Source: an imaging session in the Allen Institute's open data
# A motor cortex neuron that waits for the spout it is meant to move

One neuron in this mouse's motor cortex was wired to a water spout. The brighter the cell glowed, the faster the spout slid towards the mouth. The mouse succeeded on its first 29 trials, the neuron burst before every reward, and its activity just before the spout arrived more than doubled as the session went on. It looks like an animal learning to command a single cell.

The order of events suggests something else. The neuron was nearly silent while the spout was far away. Noise in the measurement carried the spout most of the distance, and the neuron fired once the spout was close, usually as the mouse touched it. That burst sped up only the last stretch. When a harder setting and a dimming image kept the spout from coming close by itself, the neuron did not step in, and performance collapsed.

The session therefore shows mainly what a patch of upper motor cortex does as a mouse meets a spout, drinks and loses it again. It also suggests how such activity, placed inside a feedback loop, can pass for control.

## The circuit and the task

Layer 2/3 of motor cortex is a meeting point for touch and movement. In the mouse's forelimb region, somatosensory cortex mainly excites layer 2/3 cells, which in turn excite the deep neurons that project to the spinal cord (Yamawaki and colleagues, eLife, 2021). In the tongue and jaw region, motor cortex activity encodes the direction of licking (Mayrhofer and colleagues, Neuron, 2019).

Mice can learn within minutes to drive one chosen layer 2/3 cell, called the conditioned neuron. In the published version of this task, its activity roughly doubled over 40 trials, hit rates rose, and most surrounding cells changed little (Daie and colleagues, bioRxiv preprint, 2026). There, the cell was chosen for its weak response to the start cue, and a pole on the spout let the whiskers sense its approach.

Here, calcium signals were imaged 58 times a second, 150 µm deep in the primary motor cortex of a water-restricted, four-month-old female. The experimenter outlined 28 cells: the conditioned neuron and 27 others, which I call its neighbours. The mouse's genetics suggest that excitatory cells were the target, but the records do not name the indicator, confirm the cell types or say how much training came before. Each signal includes some light from surrounding axons and dendrites. Response sizes below are percentage changes in fluorescence.

After a short recording at rest, the task ran for 11 minutes. A sound began each trial, and the spout advanced whenever the conditioned neuron's brightness exceeded a fixed threshold. Covering 7 mm within 10 seconds made a hit, and the next touch of the spout released water. The spout was pulled back three or more seconds later, and after a hit only once the neuron had gone quiet. Around trial 14 the task was made harder, with 26% less speed for the same signal. The mouse hit on 40 of 53 completed trials.

## 1. The conditioned neuron fires as the spout comes close

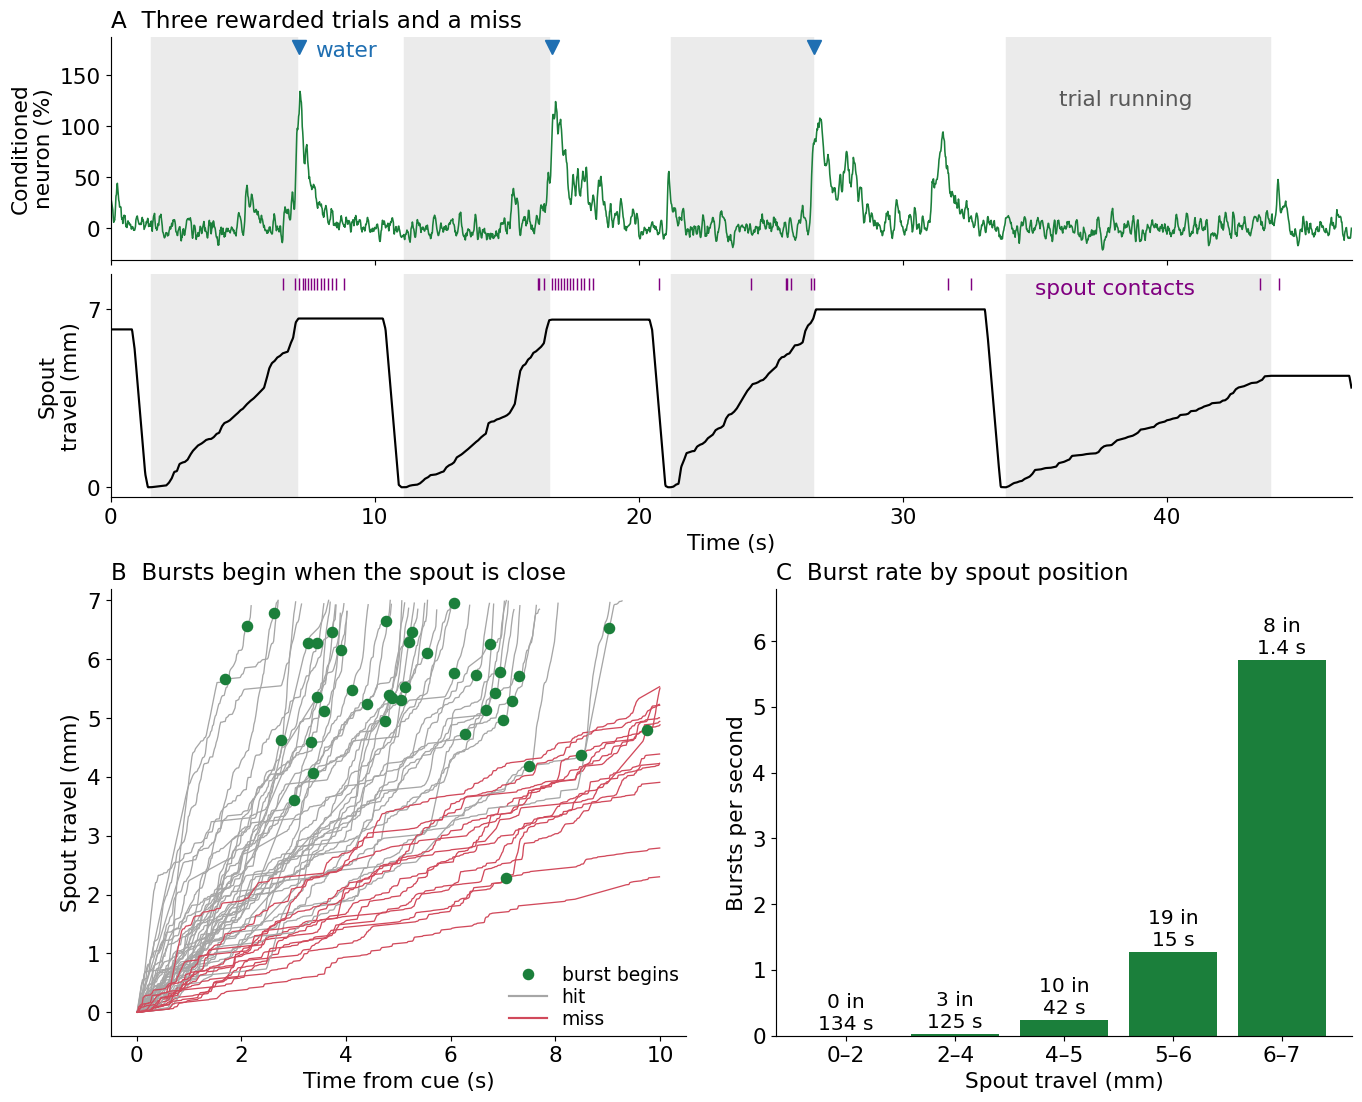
The conditioned neuron ignored the start of a trial, as it was probably chosen to do. In the first 1.5 seconds after the cue, its signal averaged less than 1% above baseline. Yet on all 40 hits it produced a burst, meaning a rise of more than 40%, around the time the spout arrived. The median peak was 103%. At rest, its largest event had been 68%.

These bursts began anywhere from 1.7 to 9.0 seconds after the cue, but at a fairly constant place. The median starting point was 5.4 mm along the track, and half began between 5.0 and 6.0 mm.

A burst moves the spout, so bursts are bound to be followed by arrival. The telling measure is where the spout stood just before the cell fired. While the spout was advancing through the first 4 mm, the neuron started 3 bursts in 259 seconds. Beyond 4 mm it started 37 in 58 seconds, a rate about 55 times higher. Counting small events too, the difference was still ninefold. Spout position predicted bursts on held-out trials far better than elapsed time did.

Water was not the trigger. The burst began before the water on every hit, by a median of 0.46 seconds. On two misses that ended at 5.5 mm, the neuron gave bursts of 78% and 114% with no reward at all.

But closeness alone was not enough. Five other misses left the spout standing at 4.9 to 5.2 mm for three seconds, and none drew a burst. With the spout parked at the mouth after rewards, the neuron gave about 25 further bursts in 181 seconds, roughly a tenth of its rate over the last 2 mm of the approach.

The probable mechanism is positive feedback through the apparatus. A close spout prompts the mouse to engage it, the neuron fires, and the firing brings the spout closer still. Because a burst soon ends the trial, most of it went unused. It peaked after arrival on 37 of 40 hits, and 90% of the cell's calcium transient signal fell between trials, when it could not advance the spout.

## 2. The neighbours split into rising and falling cells

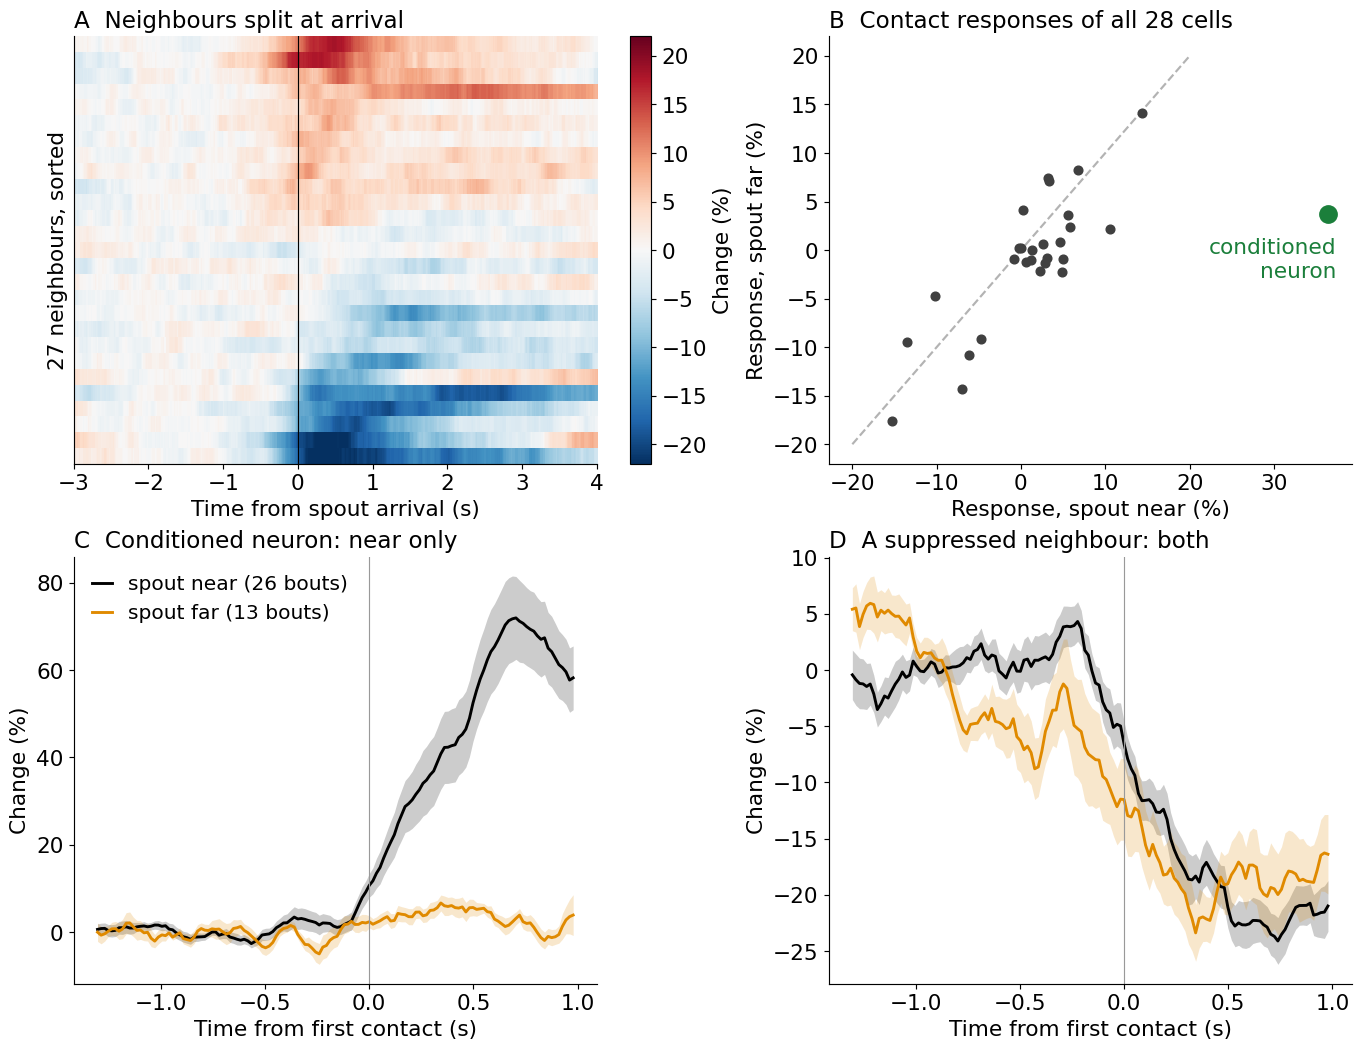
Nearly the whole sample changed as the spout arrived (panel A; shading on the curves shows standard errors). In the second after arrival, 12 of the 27 neighbours rose and 11 fell, by more than randomly shifted event times could explain. The rises ranged from 4% to 15% and the falls from 3% to 22%, so the average barely moved. The conditioned neuron rose 63% over the same second. The pattern across neighbours was almost identical on odd and even trials (correlation 0.98).

The change unfolded in sequence. The earliest rising and falling neighbours were halfway through their responses as the conditioned neuron's burst began. Three other strongly suppressed cells reached that point 0.3 to 0.6 seconds later. One cell climbed slowly and peaked about two seconds after arrival, well into drinking.

Few cells were needed to tell arrival from approach. On held-out trials, one randomly chosen neighbour was right 70% of the time, three 80%, and eight 87%, about as good as all 27. The conditioned neuron alone scored 96%, although it helps to cause arrival. In contrast, the neighbours together gave no usable linear readout of the spout's position before the mouse first touched it. These cells mark the encounter much more clearly than the approach.

Brain motion is an unlikely explanation for the whole pattern. Of the 23 responses, 22 survived allowing for motion, measured twice a second, and 20 survived removing the signal shared across cells. Some small rises may still belong to surrounding fibres. The falls suggest that many cells were active while the mouse waited, then lost excitation or were inhibited as it went for the spout. Calcium signals cannot separate those two causes.

## 3. The neighbours follow early contacts that the conditioned neuron ignores

The mouse sometimes touched the spout early, while it was still in the first 4 mm. These 13 bouts of contact can be compared with 26 that began beyond 5 mm (panels B to D above).

The neighbours gave much the same pattern for both, with a correlation of 0.85 across cells. The falls were of similar size: one suppressed cell fell 18% for far contacts and 15% for near ones. One excited cell rose 14% for both, but the rising cells as a group were weaker for far contacts, at about 3% against 6%. Much of the pattern therefore needs neither arrival nor water.

The conditioned neuron rose 36% for near contacts and only 4% for far ones. On 30 to 35 of the 40 hits, depending on how onset is defined, a contact began within 0.15 seconds of burst onset. Contacts are so frequent near arrival that 22 to 29 would do so by chance, so the evidence for precise locking is modest. Nor did the cell simply count licks. Fresh contacts made later, with the spout parked at the mouth, drew a quarter or less of the response to near contacts during the approach.

My guess is that the neighbours reflect the general act of going for the spout, while the conditioned neuron reflects something narrower, such as the object meeting the lips or the movement that starts a drinking bout. The sensor does not identify what touched it. Far contacts tended to last longer and could have been made with a paw, and near bouts soon led to water. The two kinds may thus differ in more than distance.

## 4. Withdrawal of the spout is an event of its own

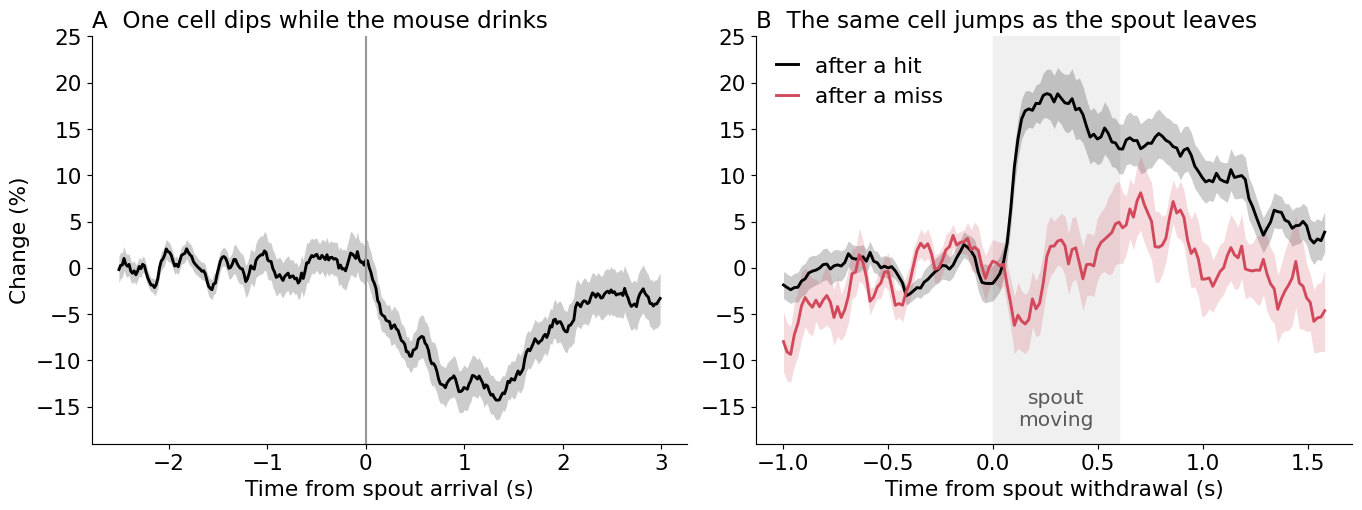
Several seconds after each reward, the spout pulled back in about 0.6 seconds. Thirteen of the 27 neighbours rose as it left, and at most one fell. Eight of the 13 had been suppressed at arrival, and some of these were already recovering. Only seven rises survived removing the signal shared across cells, so the rest may belong to surrounding fibres. Withdrawal waited for the conditioned neuron to go quiet, but quiet moments with the spout still in place brought no reliable rise.

The clearest cell dipped by 14% during drinking, then jumped by 20% at withdrawal. It reached half that height in about 0.1 seconds and responded on 36 of 40 trials. It responded about as strongly on the 15 withdrawals with no registered contact, and after allowing for measured brain motion.

After the 13 misses, the same motor pulled the spout back from further away, and no cell responded reliably. The average response was also smaller, 1% or less against 2.8%. Fatigue does not explain the difference in the clearest cell: late in the session it still rose about 17% after hits, against −1% after misses.

The speed suggests a sensory response to an object leaving the face, or a quick movement provoked by it. Motor noise alone should have worked after misses too. An effect of the recent reward remains possible, because every withdrawal from the closest position followed one. The start cue, about 0.7 seconds later, produced no detectable fast rise in any cell, though the fading withdrawal response could have hidden a small one.

## 5. Noise moved the spout, until dimming and a harder setting stalled it

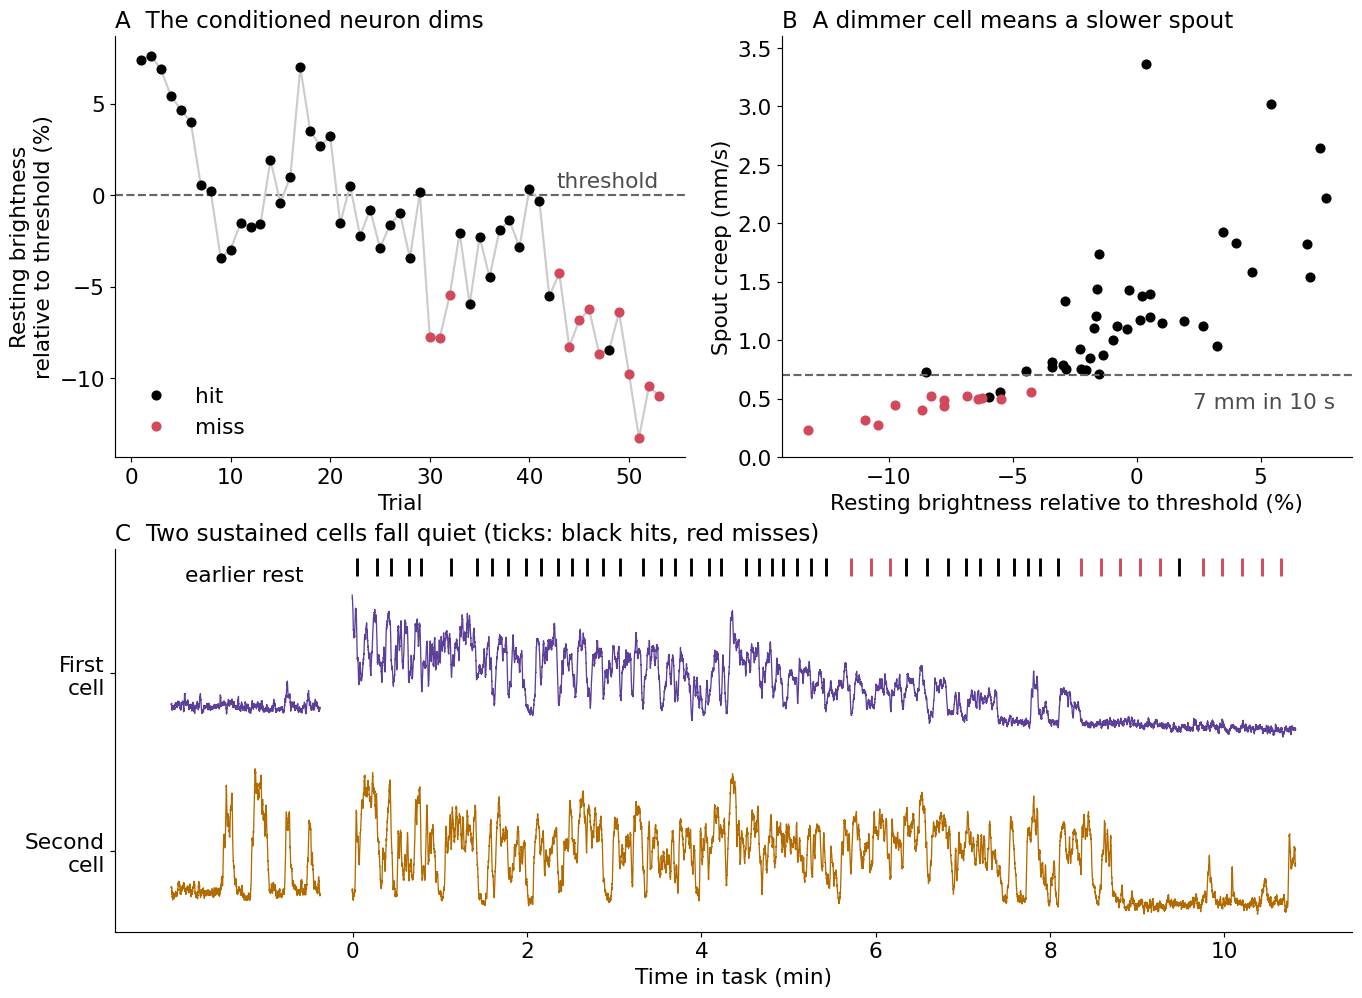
If the neuron waits for the spout, something else must bring the spout in. About 80% of all forward travel occurred while the neuron showed no detectable calcium transient.

The threshold lay close to the cell's resting brightness, and in the first trials below it. The measurement also flickered by about 12% from frame to frame. Upward flickers advanced the spout, while downward ones could not pull it back. The result was a steady creep. Each trial's resting brightness plus random noise of the measured size reproduced about 85% of the creep speed and tracked it from trial to trial (rank correlation 0.91). Undetected spikes may have contributed, as did brief freezes of the control signal.

Creep largely decided the outcome. On 38 of 40 hits it was fast enough to have finished the trial unaided. Hits and misses already differed in their first two seconds, at a median of 1.1 against 0.5 mm per second. The neuron's transients saved an estimated median of 0.9 seconds per hit.

Between the first five and the last five trials, the cell's resting brightness fell 16%, and creep slowed from 2.2 to 0.3 mm per second (panels A and B). The harder setting alone would have slowed it only to about 1.7, but it mattered at the margin. At the original setting, about 10 of the 13 misses would have reached the point where bursts usually began. All 28 cells dimmed, the neighbours by about 21%. That points to bleaching or a shift in focus or optics, though a general fall in activity could add to it.

One episode separates brightness from the mere passage of time. On trials 30 to 32, the cell's resting level dropped by 6%, and the mouse missed three times running. The typical neighbour lost only 1%, so this dip was not general and could reflect a slight tissue shift or less background firing. The level recovered, and ten hits followed. It then sank again, and the mouse won only one of the last 11 trials. On misses the spout got no further than 2.3 to 5.5 mm. The cell itself could still fire: it doubled its brightness late in the session when the spout came close.

## 6. The burst came earlier but did not grow

In the last second before arrival, the conditioned neuron's activity rose from 6% on the first 13 hits to 16% on the later 27. The trend across trials was strong (rank correlation 0.70), and it resembles the published signature of learning.

But the burst did not grow. It was present on the very first trial, and its median peak was 135% on the early hits and 98% on the later ones, with no steady trend. What changed was its lead over arrival, from 0.14 to 0.34 seconds, so more of the burst fell before arrival. The harder setting and dimmer cell slowed the spout's final run, but that explains about half of the extra lead at most. The rest arose because later bursts began with the spout further out, at 5.3 mm of travel against 6.0 mm.

That shift could be learned anticipation. It could also be passive, since a slower spout travels less far during any fixed reaction time. The lead still lengthened across trials once creep speed was taken into account, but the shift in starting point was no longer reliable.

Other signs of learning were missing. With the spout in the first 4 mm, the neuron was active about 2% of the time on both early and later hits. Trials lengthened, from a median of 3.4 seconds for the first eight to 7.1 seconds for trials 33 to 42. The session gives no clear evidence that the circuit learned, though a small learned advance in timing remains possible.

## 7. Two cells stay on for minutes, then fall quiet

Two neighbours behaved unlike the rest (panel C above). The first was almost silent at rest. In the first 100 seconds of the task it was 56% brighter, while the typical cell was 4% dimmer. It stayed active through the waits and paused as the spout arrived. Its activity waned, became intermittent, and ended for good at 8.3 minutes, just as the final run of misses began.

The second cell switched between low and high states even at rest. It spent 84% of the task in its high state until 8.7 minutes, and 10% or less afterwards. Loss of focus is unlikely to explain this, because the switch was abrupt and the cell later lit up again briefly.

These cells may follow engagement, or a posture the mouse held while expecting water. Both stayed active through the first three misses, from which the mouse recovered. Both went quiet in the run from which it did not. In the last four trials the mouse never touched the spout, though it travelled only 4.2 mm at most. Against a simple engagement signal, the first cell was silent through two hits shortly before that run, and through the one late reward. This is a single transition, with no measure of pupil or posture, so the interpretation is a guess.

## What this session adds

In this mouse, most of the sampled layer 2/3 cells followed dealings with the spout, whether through touch or movement. Many fell quiet or rose when the mouse went for it, one fired most strongly as it came close, and a quarter to a half responded when it left. The cells were hand-picked, so these fractions need not hold for motor cortex at large.

The conditioned neuron began the session with a response that suited the last stretch of the task, whether or not earlier training had shaped it. A plausible reason it acquired no response to the distant spout is that none was needed: for 29 trials, waiting always worked. When waiting stopped working, the neuron rarely fired with the spout far away, so there was little for reward to strengthen. That account could be tested by moving the spout independently of the cell. If it is right, the neuron should burst at about the same distance whether or not it is in control.

